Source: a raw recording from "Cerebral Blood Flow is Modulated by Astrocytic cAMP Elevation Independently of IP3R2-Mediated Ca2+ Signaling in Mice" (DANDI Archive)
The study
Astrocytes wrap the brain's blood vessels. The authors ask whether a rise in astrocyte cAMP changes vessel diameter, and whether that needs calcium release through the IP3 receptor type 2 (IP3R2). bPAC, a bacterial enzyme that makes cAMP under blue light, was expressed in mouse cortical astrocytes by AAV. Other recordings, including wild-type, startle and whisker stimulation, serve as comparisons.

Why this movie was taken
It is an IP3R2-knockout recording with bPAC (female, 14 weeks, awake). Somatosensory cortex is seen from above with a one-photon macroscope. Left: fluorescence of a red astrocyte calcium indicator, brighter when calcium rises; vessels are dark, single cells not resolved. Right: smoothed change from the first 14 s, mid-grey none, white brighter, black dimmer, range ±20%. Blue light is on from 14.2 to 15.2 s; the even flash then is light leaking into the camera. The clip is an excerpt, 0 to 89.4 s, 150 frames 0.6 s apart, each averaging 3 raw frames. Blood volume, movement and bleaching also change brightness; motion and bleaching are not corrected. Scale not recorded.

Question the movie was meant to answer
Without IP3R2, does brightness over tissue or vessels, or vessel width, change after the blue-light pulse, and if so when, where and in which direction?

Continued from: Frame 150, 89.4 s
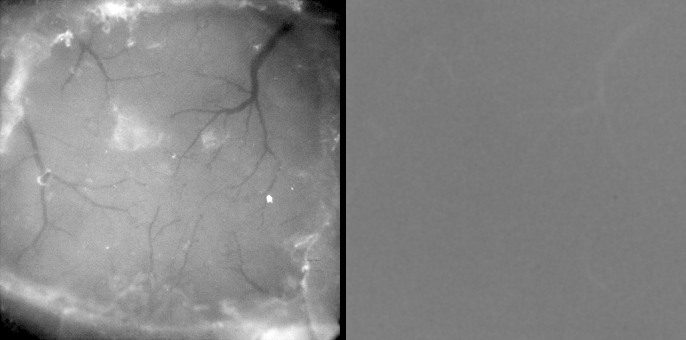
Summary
Astrocytes wrap cortical vessels with endfeet and can influence vessel diameter. Here blue light drives bPAC to make cAMP in astrocytes lacking IP3R2, their main route for releasing stored calcium; cAMP itself is not visible. Before the pulse, the pooled calcium signal drifted by less than 1%, and vessel darkness swung by up to about 8% without a change in width. The flash at 14.4 to 15.0 s was light leak. From 15.6 s the tissue brightened, reaching 2.8% overall and 4.4% over the left and lower-left tissue at 19.2 s, and was back at baseline by about 23 s. Nothing later exceeded 0.5% above baseline. Dips of about 1% recurred to the end, over a slow sag of under 1% that bleaching could explain. Vessels paled briefly and repeatedly, most strongly at 30.0 s and at 87.0 to 89.4 s, by 10 to 15% in contrast. Brain shifts were far too small to explain most of this, so changing blood content is the likeliest cause.

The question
Yes for tissue brightness, no for vessel width. Without IP3R2, the tissue brightens after the pulse, peaks about 4 s after its end and fades within about 8 s, strongest toward the left and lower left. The rise is at least three times any other positive excursion in the clip, and a comparable one follows the pulse in all four other bPAC recordings examined, three knockout and one wild type, peaking at 2.5 to 5.1% of raw tissue brightness. A 370 s startle-session recording of the same mouse, corrected for slow trends, never exceeded 0.6%. The signal is therefore evoked by the pulse and does not require IP3R2. Whether it is calcium raised by cAMP is not shown: no light-only control without bPAC was available, and blood volume was not measured separately. Vessel widths stayed within a few percent. One stretch of the largest trunk was 3 to 4% narrower around 36 s, but in another recording of the same mouse it was about 4% wider at that time, so no consistent constriction or dilation follows the pulse. Light traces on the trunk at 19.2 s were no larger than spontaneous ones.

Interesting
First, the brightening grew for about 4 s after the light ended. Direct light activation of a red indicator is unlikely to do this, because in R-GECO1 that effect halves within about a second (PMC3586699). It could be calcium entering or leaving stores without IP3R2, or less absorbing blood. Confidence that it is evoked is high, and that it is calcium moderate. A recording without bPAC and a calcium-insensitive reference would separate these.

Second, the signal ended early although cAMP should last longer: in neurons, currents driven by bPAC's cAMP halved in about 10 s (PMC8522238). In the one wild-type recording, the lower-left tissue was still about 2% bright at 24.6 s, when all four knockouts were within about 1% of baseline or below it. IP3R2 might prolong the response rather than start it. Confidence is low with one wild type; more animals with matched expression would test it.

Third, vessels changed darkness every few seconds without measurable width change, sometimes in opposite directions in different trees. This suggests local, spontaneous changes in blood content. Confidence is moderate; haemoglobin imaging with movement and pupil tracking would test it. Blue light alone can also dilate cortical arterioles in mice without light-sensitive proteins (PMC5290324), so light controls are needed for any vessel claim.

